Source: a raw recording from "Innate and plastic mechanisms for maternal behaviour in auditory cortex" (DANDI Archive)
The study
Mouse pups away from the nest emit ultrasonic distress calls, and virgin females can learn to retrieve them while co-housed with a mother and litter. The authors imaged excitatory or inhibitory neurons in female auditory cortex during tones, pup calls and tempo-morphed calls, to ask how much call sensitivity is innate and how pup experience and oxytocin shape it.

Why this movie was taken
NV36, a C57BL/6 virgin, was co-housed, tested for retrieval every 12 hours and imaged at several stages; this is 48 h after first retrieval. In vivo two-photon imaging of a calcium indicator (not named) in excitatory neurons; a cell brightens as calcium rises with firing. Calls with changed inter-syllable intervals were played; the session name includes 61f, listed as a prototype call, but sound times are not stored, so brightening cannot be tied to a sound. One grey panel, 232 frames, about 0.26 s apart (3.9 Hz), 0 to 59.14 s, an excerpt of 2020 raw frames. Running mean of 3 frames (0.8 s) blurs fast events; light smoothing; fixed contrast; photon noise is noticeable. No motion or bleaching correction, so drift, tissue movement or focus changes may alter brightness. Scale not recorded; orientation uncertain.

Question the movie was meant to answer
Which excitatory neurons, if any, change calcium while morphed pup calls are played, when, and how does this vary across cells?

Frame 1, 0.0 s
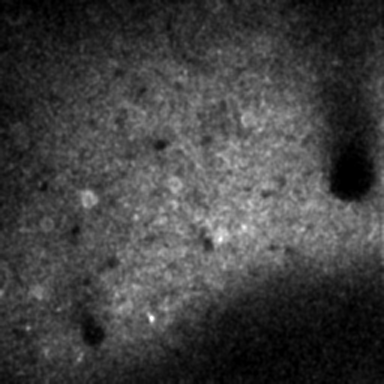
Excitatory neurons of the auditory cortex are mostly at low calcium here, embedded in a mesh of dendrites and axons that also carries the indicator and supplies most of the diffuse glow. A few somata stand out as rings, because the indicator fills the cytoplasm and is largely kept out of the nucleus. The brightest ring may be a neuron that fired recently or simply one that expresses more indicator; one frame cannot separate these. The intense small spots could be processes or autofluorescent granules. Blood vessels carry no indicator, so they probably account for the small dark holes and the large void at one edge, while the broad dark zone is probably shadow from a surface vessel, where activity would be missed.

When such a neuron spikes, voltage-gated channels admit calcium, which is then pumped out and buffered; with common indicators, the signal rises quickly and decays over about a second. Cortical excitatory cells typically fire sparsely, so few may respond to any one call. The experiment asks whether this virgin's neurons, 48 h after she first retrieved pups, respond to calls with altered syllable timing, which would indicate how narrowly they are tuned to the natural rhythm.

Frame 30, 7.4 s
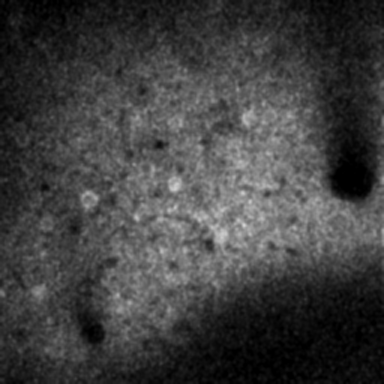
Excitatory neurons fired sparsely and at different times. One soma beside the upper small vessel went from indistinguishable from neuropil at 1.3 s to by far the brightest cell by 2.6 s. It stayed saturated to about 3.8 s, then dimmed with a time constant near 1.4 s and had faded into the background by 7.4 s. Its nucleus was darker as it rose and again as it fell, so calcium filled the cytoplasm, probably during a burst of spikes, before pumps and buffers cleared it. Another soma, nearer the centre, showed a weaker, briefer ring from about 3.1 to 4.1 s. Earlier, from about 0.5 to 1.8 s, a soma and its process lit up at the shadow's edge, as did a curved neurite below the large vessel.

The brightest ring at the start barely changed, which favours high indicator expression over recent firing. The most intense spot had mostly faded by 1.3 s; it could be an active process, or a process or granule leaving the plane, because the tissue shifted briefly in depth around 2 s. The large burst began during that shift but stayed saturated after the plane had largely returned, while steady neighbours held, so firing explains it better. Whether calls or spontaneous activity drove these cells cannot be told.

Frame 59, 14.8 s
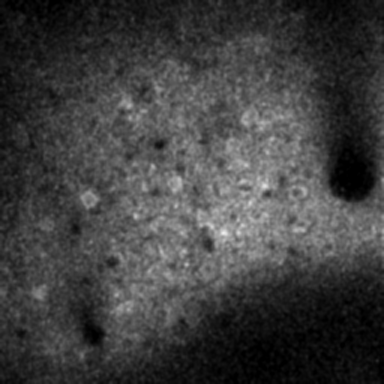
Excitatory neurons kept taking brief turns, and the earlier burster fired again. At 8.7 s the soma by a lower small vessel brightened modestly, along with a small spot beneath it that was probably a process. From 10.4 to 11.2 s the steadily ringed neuron brightened around its cytoplasm by about a third, then returned to its usual level, probably a brief firing event. At 11.8 to 12.8 s the soma beside the upper small vessel that had burst at 2.0 s became a bright ring around a darker nucleus, about half as strong as before; it was faint again by 13.1 s. By 13.6 s another neuron had lit up strongly, with a thin neurite extending from it, and a nearby soma rose more weakly. The neurite is probably a dendrite in the imaging plane, where back-propagating spikes could open calcium channels. The bright soma had dimmed by two thirds at 14.8 s, when a thin ring showed near the large void, barely brighter than the neuropil.

Vessels and surrounding texture held steady throughout, so a focus shift is an unlikely cause. Near-simultaneous activity in two neighbours could reflect shared input or chance. The neuropil did not surge, so there is no sign of a population-wide response, although weak or brief ones could be missed.

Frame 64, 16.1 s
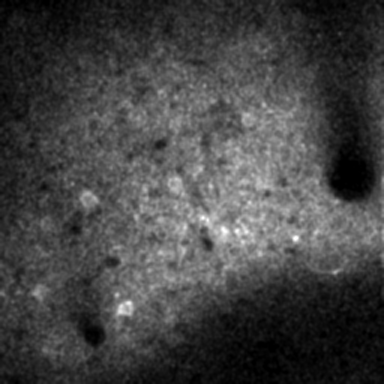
Another excitatory neuron, beside the lower large vessel, probably fired a burst here. Its soma rose from faint at 14.8 s to the brightest cell by 15.6 s and was still bright at 16.1 s, its cytoplasm outlining a darker nucleus, so calcium entry had not yet been offset by clearance. Meanwhile the thin ring near the large void was almost gone by 15.4 s. It had barely exceeded the neuropil, so noise or a very small focus change could account for it as well as calcium.

From about 15.6 s a compact spot, probably a process in cross-section, brightened near the shadow's edge. A thin curved neurite appeared beneath the void, just inside the shadow and distinct from the one that lit at 1.3 s, and small structures beside the central vessel strengthened. Vessels and the texture of the surrounding tissue stayed almost unchanged, and the rings of the steady somata varied no more than in earlier seconds, so a large depth shift is unlikely. Synaptic or dendritic calcium entry is therefore the likelier cause, although processes this thin need only a tiny movement to enter or leave the plane. The new soma's gain is far too large for such a movement and is best read as firing.

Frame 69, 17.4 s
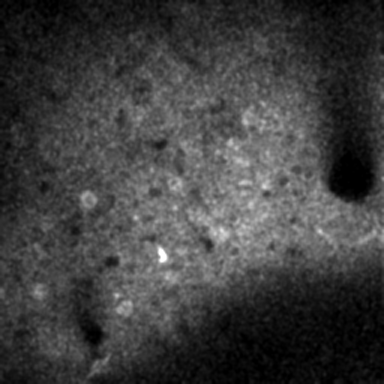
Several thin processes probably took up calcium in turn while the burst beside the lower large vessel was cleared. That soma dimmed to a modest ring by 16.9 s, with a time constant near 1.1 s, as expected when pumping and buffering follow a burst. Over the same second the compact spot and the curved neurite near the shadow's edge vanished.

The soma and process at the shadow's edge beneath the lower vessel lit up again from 16.4 s and peaked near 16.9 s, in the place where they had shone at about 1.8 s. By 17.4 s the curved neurite that had lit below the large void at 1.3 s was also brightening again. Vessels and tissue texture changed very little, so renewed calcium entry explains these returns better than a large movement, although a shift of a micrometre or so cannot be excluded for such thin structures. Near the far edge of the tissue, another soma formed a ring at 16.4 to 16.9 s and was gone by 17.4 s, a possible brief transient.

A comma-shaped body, brighter than any soma, emerged at 16.9 s and kept strengthening. It could be a process filled with calcium or an autofluorescent granule entering the plane; the abrupt rise in still tissue leans toward calcium.

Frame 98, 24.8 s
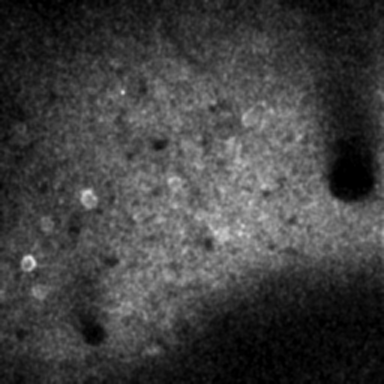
Excitatory somata were mostly quiet for several seconds, then two lit up in turn. A steadily ringed neuron near the upper end of this cluster brightened from about 23.3 to 23.8 s and had partly dimmed by 24.8 s, as expected when calcium entry from a burst gives way to clearance. The gain was concentrated on one side, so thicker cytoplasm there, or an active process or cell touching it, may have contributed. By 24.8 s a second soma, invisible at 23.6 s, had become the brightest ring, its nucleus dark. Neighbouring somata and vessels changed little, so firing explains this better than a focus shift. Just before them, at 22.3 to 23.0 s, the soma beside the upper small vessel showed only a faint ring, far weaker than its bursts at 2.0 and 12.0 s. The offsets argue against a single synchronous response, but a shared call with different delays remains possible.

The comma-shaped body stayed intense until about 18.2 s, shrank to a sliver by 18.7 s and was gone by 21.0 s. The neurite near the void peaked at 17.9 s and faded within a second or so, and the structure beneath the lower vessel also dimmed early. The tissue held its depth throughout, so falling calcium explains these losses better than movement, although thin processes could still slip out of focus.

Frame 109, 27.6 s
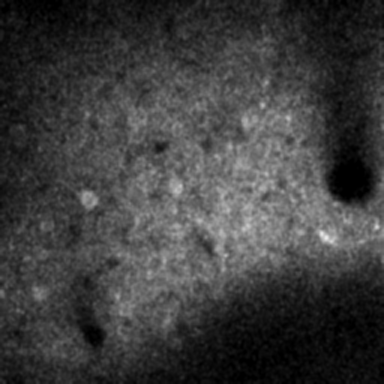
The neuron that had just lit up near the tissue's far edge probably stopped firing and cleared its calcium. Its soma was still intense at 25.3 s, fell to a faint ring by 25.9 s and was hardly distinguishable by 26.6 s, a time constant of about 0.6 s. The soma just below it stayed visible and the tissue held its depth until about 27 s, so calcium decay rather than defocus explains the loss.

No other soma clearly fired. From about 27 s the tissue did shift in depth: a small central vessel lengthened into an oblique dark streak by 27.6 s, and the steadily ringed neuron became a dimmer, filled disc by 27.1 to 27.6 s. A small bright spot had already vanished by 25.9 s, before that shift.

Between 27.1 and 27.6 s an intense, short structure appeared below the large void, with a smaller spot beside it. The same neurite lit up at 17.4 s while the tissue was still, so dendritic or axonal calcium is a real possibility, but this time it brightened just as the plane moved, and the two causes cannot be separated.

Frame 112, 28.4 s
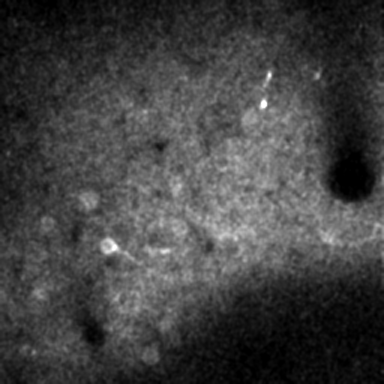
One excitatory neuron beside a small vessel has probably fired a burst, although it did so while the tissue was moving. Its soma was not distinguishable at 27.9 s, was a faint ring at 28.2 s and is the brightest cell by 28.4 s, with a dark nucleus and a thin process, probably a dendrite, that shares the glow. Calcium entering soma and dendrite together during spiking would look like this, and the frame averaging would stretch a sudden onset over these steps.

Entry into the plane remains an alternative, because the tissue is still displaced in depth: the oblique central vessel contracts toward a compact hole, steady somata remain filled discs, and a new dim soma appears at the shadow's edge. However, the brief depth shift near 2 s did not reveal this cell, and it is now far brighter than any resting soma. Meanwhile the structure below the void fades after 28.2 s, while two aligned spots near an upper soma grow steadily from 27.6 s and a short streak appears near the central vessel. These are probably neurites crossing the plane, possibly with some dendritic calcium. A soma that fades while the plane holds would confirm firing.

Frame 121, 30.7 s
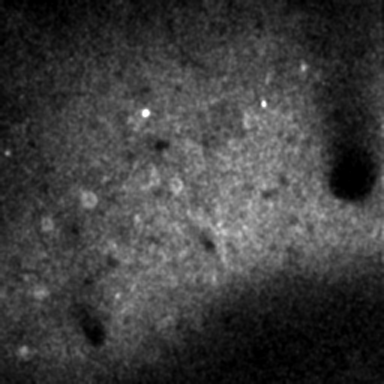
The neuron beside the small vessel probably stopped firing and cleared its calcium. Its soma peaked at 28.7 to 28.9 s, halved by 29.7 s and was almost lost in the neuropil by 30.7 s, a smooth decay with a time constant near 1 s, like the earlier bursters whose tissue was still. By 29.2 s the tissue had recovered much of its earlier depth and changed only slowly while this soma faded, so the test I proposed now favours a burst. The dendrite disappeared by 29.2 s while the soma stayed bright; thin dendrites can clear calcium faster, but the process may also have left the plane.

Some movement continued elsewhere: the dim soma at the shadow's edge faded out, the neurite below the large void was lost, and steady somata sharpened into rings by 30.7 s.

Several small processes appeared on different schedules. One above the upper small vessel emerged at 28.7 s and was strongest at 30.7 s, whereas one near the central vessel was visible only from 29.7 to 30.2 s. They are probably neurites crossing the plane, with local calcium entry possible.

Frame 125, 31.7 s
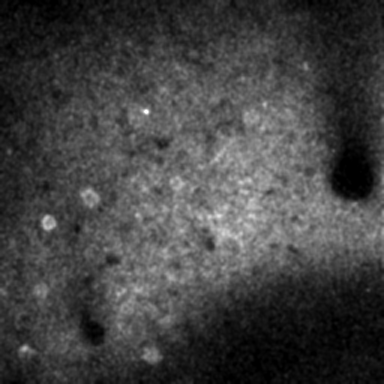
An excitatory neuron to one side of the steadily ringed soma probably fired. Its faint ring at 31.2 s brightened by 31.5 s and is the brightest soma at 31.7 s, its cytoplasm outlining a dark nucleus. The cell was already outlined at 30.7 s, and its steady neighbour sharpened with far less gain, so calcium entry during spiking explains this better than movement alone. At the shadow's edge near the lower vessel, another soma appeared at 31.5 s and strengthened by 31.7 s. It lies where the dim soma came into view at 28.4 s and then faded, so a return of the plane to a similar depth is likelier than firing.

The plane did shift: the steady soma blurred into a disc at 31.2 s and became a ring again, while a soma below the upper small vessel faded out. The intense spot above that vessel and a separate one nearer the void shrank together from 31.2 s. Their shared decline favours processes leaving focus over independent calcium decay. A thin, straight neurite emerged by 31.7 s, probably for the same reason.

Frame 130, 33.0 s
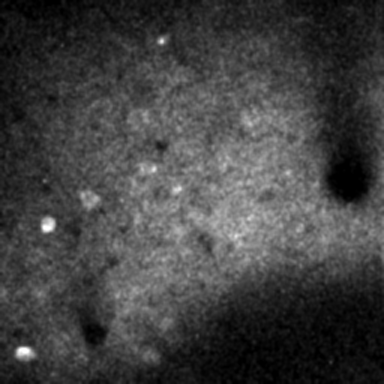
The neuron beside the steadily ringed soma probably kept firing, or at least kept its calcium high, while the tissue moved through the imaging plane. It brightened further to about 32.8 s and was still bright at 33.0 s instead of decaying. Its dark nucleus filled in by about 32.8 s, as the steady neighbour also turned from ring to disc. The plane is therefore probably grazing cytoplasm above or below both nuclei, which may contribute to the extra brightness.

From 32.8 s the soma beside the upper small vessel, which had burst at 2.0 and 12.0 s and barely stirred near 22.5 s, rose again. It was weak, but it fits that cell's interval of about 10 s, and the moving plane may have hidden part of it.

At the tissue's far corner, a body grew from a small cap into an intense, solid oval. It may be an active soma, but growth during a shift fits entry into the plane equally well. The soma at the shadow's edge faded after 32.3 s, which does not settle whether it had fired.

Near the central vessel, a spot strengthened to 32.5 s, linked to a line on one side, then showed an oblique tail at 32.8 s and vanished by 33.0 s. This changing outline suggests a neurite sectioned at successive depths, though local calcium entry remains possible.

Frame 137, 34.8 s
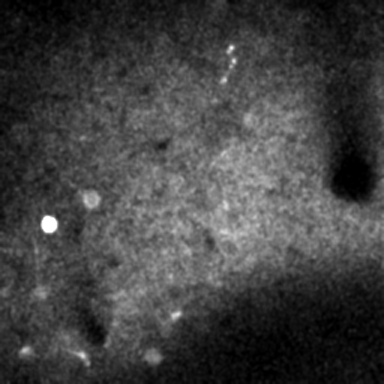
The neuron beside the steadily ringed soma probably fired a second, stronger burst. Its soma dimmed through 33.8 s, through calcium clearance, defocus or both, then returned as a ring around a dark nucleus at 34.3 s and became intensely bright by 34.6 to 34.8 s. The steady neighbour regained its ring over the same interval with little gain, so refocusing cannot account for the surge. The nucleus is now hidden probably because the signal saturates the display, not because the plane left it. A faint, thin process below the cell, visible by 34.6 s, may be its dendrite, but no connection is resolved.

The tissue also shifted, with its largest excursion near 33 to 34 s: the far-corner body shrank, a soma at the shadow's edge became distinct, and short neurites appeared near the lower vessel. A beaded process far from the bursting cell strengthened from 34.6 s, probably an axon with varicosities entering the plane, although calcium entry during spikes could also light it.

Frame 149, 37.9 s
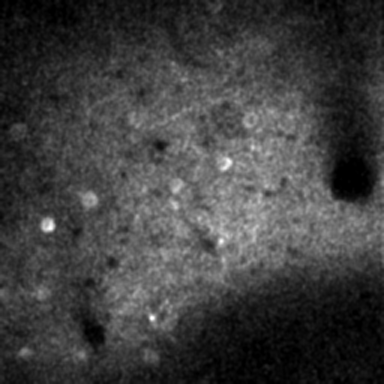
The neuron beside the steadily ringed soma is clearing the calcium left by its large burst. It stayed saturated through 36.9 s, dimmed by 37.4 s and shows a darker nucleus again by 37.9 s. That slow course fits a prolonged burst or a large calcium load, since clipping hides when decay began. The faint process below it disappeared by 35.3 s while the soma stayed bright, so it either left the plane, cleared faster or was never its dendrite.

Farther below, a dim soma brightened from 35.8 s, peaked at 36.4 s and faded by 37.9 s. It probably fired briefly, as the steady soma showed no matching rise.

Depth also shifted. Nearer the centre, where a ring had lit briefly at 3.6 s, a soma emerged at 35.8 s and became a lasting, lopsided ring. It is probably the same cell, but firing and entry into the plane cannot be separated here. The beaded process dwindled from one end and was gone by 37.4 s, as expected for an oblique axon leaving focus, though calcium decay could contribute.

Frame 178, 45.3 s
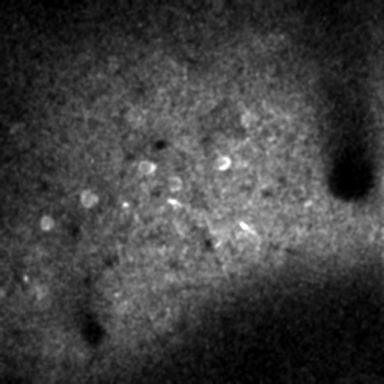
Excitatory neurons fired in overlapping turns while an earlier burster finally cleared its calcium. The neuron beside the steadily ringed soma had not simply been decaying: it jumped back to saturation at 38.9 to 39.2 s and was still saturated at 40.5 s, so it probably fired another burst. It dimmed from about 41 s, rose a little again to 42.8 s, and was a modest ring by 45.3 s. The lopsided soma grew from 41.2 s into a nearly filled body at 42.8 s and was a lopsided ring again by 44.0 s. Its rise from an already visible ring favours firing.

The soma beside the upper small vessel then fired another strong burst. It went from a faint ring at 42.8 s to saturated by 43.3 s, held that to about 44.0 s and had largely faded by 45.3 s. It is the cell that lit at 2.0, 12.0 and, weakly, 32.8 s, so it is recurring at multiples of about 10.3 s. Such regularity suggests a repeating drive, possibly the played sounds, rather than chance. Steady somata showed no matching surge.

The dim somata in the far-corner region faded by 42.8 s, and depth shifted near 41 s. A process near the central vessel appeared at 40.5 to 41.5 s, vanished, then returned as a streak with a curved tail at 45.3 s. It is probably one neurite crossing the plane repeatedly, or activated twice.

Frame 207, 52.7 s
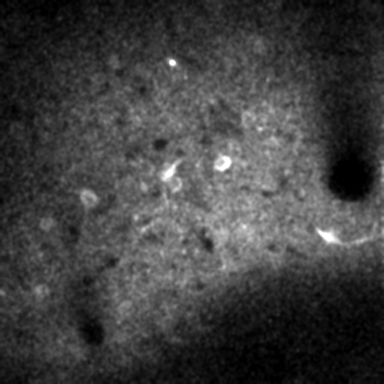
Somatic firing was sparse for most of this interval. The soma beside the upper small vessel had faded into the neuropil by 46.6 s while steadier cells stayed visible, as expected from calcium clearance. The central crescent-shaped soma dimmed at 47.9 and 50.2 s, close to two small depth shifts, then became a brighter ring by 52.7 s, above its level when the tissue was equally well aligned near 49 s. Renewed firing is therefore the likelier cause of that rise, with refocusing adding to it.

A long curved process between the large void and the shadow lit up at 51.5 s, where one had shone at 1.3, 17.4 and 27.6 s, and by 52.7 s one end had thickened into an intense tapered body. By then a spindle-shaped body with a branch lay beside another soma, and a distant compact spot had appeared. The tissue was fairly steady from 51.5 to 52.7 s, so calcium entry into these processes may well have contributed; small movements could also bring dendrites or cell edges into view.

Near the lower shadow edge, an intense spot present from about 46.8 s became beads at 49.2 s and a streak at 51.5 s, fitting one neurite cut at different depths.

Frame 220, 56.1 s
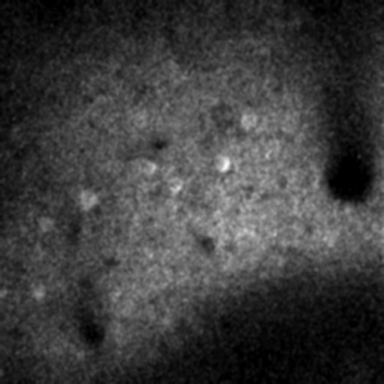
The excitatory neuron beside the upper small vessel fired again and cleared its calcium within this interval. Its soma was lost in the neuropil at 52.7 s, a faint ring at 53.3 s, and intense around a small dark nucleus by 53.8 to 54.3 s. It then dimmed through 55.0 and 55.6 s to a faint patch at 56.1 s. The central crescent-shaped soma changed far less up to 55.6 s, so calcium entry followed by slower pumping explains this course. The soma lies in the same place relative to the vessel and its neighbours as the one that lit from 2.0, 12.0, 32.8 and 42.8 s, so it is almost certainly one neuron recurring about every 10.3 s, with only a faint ring at the turn near 22.5 s. A repeating drive such as the played sounds would produce this, with a strength that varies from turn to turn.

The spindle-shaped body, the tapered process near the void and the distant compact spot all faded by about 55.0 s. They dimmed gradually before the tissue next moved, so calcium decay explains their loss at least as well as movement. By 56.1 s several rings had blurred into discs and the crescent had dimmed, so another depth shift, strongest near 56.4 s, probably exaggerates the burster's final fading.

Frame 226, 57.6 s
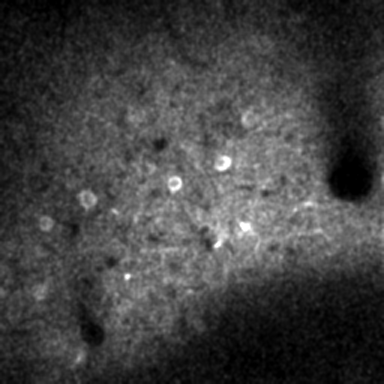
An excitatory neuron between the upper small vessel and the central crescent-shaped cell probably began firing at the end of this interval. Its soma was a blurred patch that dimmed by 56.6 s and a faint but resolved ring from 56.8 to 57.3 s. It jumped to a bright ring around a dark nucleus at 57.6 s. Because the cell was already outlined, with little gain for half a second, calcium entry explains the jump better than refocusing.

The crescent-shaped soma brightened earlier and more gradually, mostly by 56.8 to 57.1 s, as other somata went from discs to rings. Its gain could therefore be refocusing, firing or both, and the offset argues against one synchronous response.

Two compact bodies near the lower central vessel emerged from 57.1 s and were intense by 57.6 s, with thin neurites spreading toward the large void. That vessel also changed outline, so processes entering the plane remain likely. Their strongest gain coincided with the soma's jump, however, leaving shared calcium activity possible.

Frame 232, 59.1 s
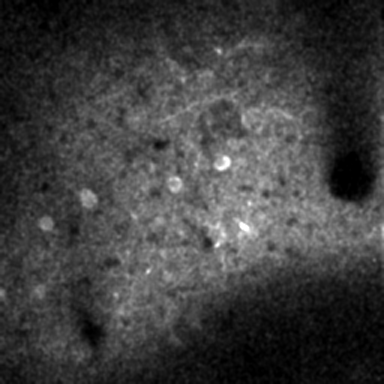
The neuron between the upper small vessel and the crescent-shaped cell probably finished a brief burst and cleared its calcium. Its soma peaked at about 58.1 s, with its nucleus partly masked, then dimmed from 58.4 s to a modest ring by 58.9 to 59.1 s. The crescent-shaped neighbour stayed bright and the burster remained outlined, so clearance explains the fall better than loss of focus. This supports the earlier reading of its jump as firing. The neuron that had stayed active from 31.5 s also rose modestly, from a faint ring to roughly twice its resting brightness at 58.1 s, and dimmed slightly. The two may share an input, or the overlap may be chance.

Depth shifted slightly at the end: the steadily ringed soma turned from ring to disc by 58.6 s, neurites below the void faded by 58.9 s, and long thin processes emerged beyond the upper somata from 58.6 s. A dark patch there sharpened, perhaps a vessel or unlabelled cell.

The larger compact body near the lower central vessel lengthened and stayed intense through 58.6 s as the burster dimmed, then shrank. That mismatch weakens the idea of shared calcium activity and favours a process crossing the plane, though independent calcium entry remains possible.

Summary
Excitatory neurons in this patch of auditory cortex mostly stayed at low calcium, with single cells taking brief turns. When such a neuron spikes, calcium enters through voltage-gated channels and lights the cytoplasm around a darker nucleus; pumps and buffers then clear it, here with time constants of roughly 0.5 to 1.4 s. One neuron, beside the upper small vessel, recurred: it lit from 2.0, 12.0, 32.8, 42.8 and 53.2 s, with only a faint ring near 22.5 s. Other somata showed single probable bursts, peaking near 13.8, 15.9, 25.1, 28.7, 36.4 and 58.1 s, and the steadily ringed cell brightened near 10.8 and 23.8 s. The neuron beside it was bright from 31.5 s, saturated at 34.6 to 36.9 s and 39.2 to 40.5 s, and modest by 45.3 s. No population-wide surge was visible in the neuropil. The tissue held its depth well from about 4 to 27 s, then moved repeatedly, most near 28, 33 to 35, 38, 41, 48 and 56 s, after a brief shift near 2 s. Movements such as breathing or locomotion can change focus, and a few micrometres of depth alter the signal (PMC7318612).

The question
The movie answers this partly. Some excitatory neurons changed calcium, at different times and for different durations. The best candidate for a sound response is the recurring neuron: its onsets fit a 10.3 s cycle within about 0.15 s, while its strength varied widely. In this mouse's recording 24 h earlier, a cell at the matching place in the same field lit at the same points of a 40-frame recording cycle, and a neuron in another virgin did likewise. That shared timing points to the playback protocol, but without sound times it is an inference. In adult mouse auditory cortex most excitatory responses to complex sounds keep their size from one day to the next (PMC9347310), which fits a recurring responder. The other active cells did not follow this cycle. The variation in strength could reflect preference among morphed calls, trial variability or, at 32.8 s, depth movement. Effects of pup experience cannot be shown here, and averaging may hide weak responses.

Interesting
1. One neuron followed a regular cycle while most neighbours did not. I am fairly sure of the timing and that it is one cell, moderately sure that sound drives it, and unsure whether syllable timing sets its strength. Aligning the whole recording to the sound file would decide.

2. Another neuron stayed high, with at least three bursts, from 31.5 to about 43 s, off that cycle. The prolonged signal is clear; its cause, spontaneous firing or a lasting state change, is not. Sound times, movement tracking and targeted electrical recording would test this.

3. The crescent-shaped soma lit briefly near 3.6 s and was then hardly visible until 35.8 s, after which it stayed bright. It was still bright near 46 s, when the tissue again closely resembled its early state, which favours raised activity over slow depth drift; confidence is low to moderate. A depth stack and a calcium-insensitive structural label would separate them.

4. A curved process below the large void lit near 1.3, 17.9, 27.9 and 51.7 to 53.5 s. The tissue was steady at 17.9 s and fairly steady from 51.7 s, so repeated dendritic or axonal calcium entry is plausible, with movement likely contributing at 27.9 s. Confidence is moderate for recurrence, low for cause. Fast volumetric imaging could decide.

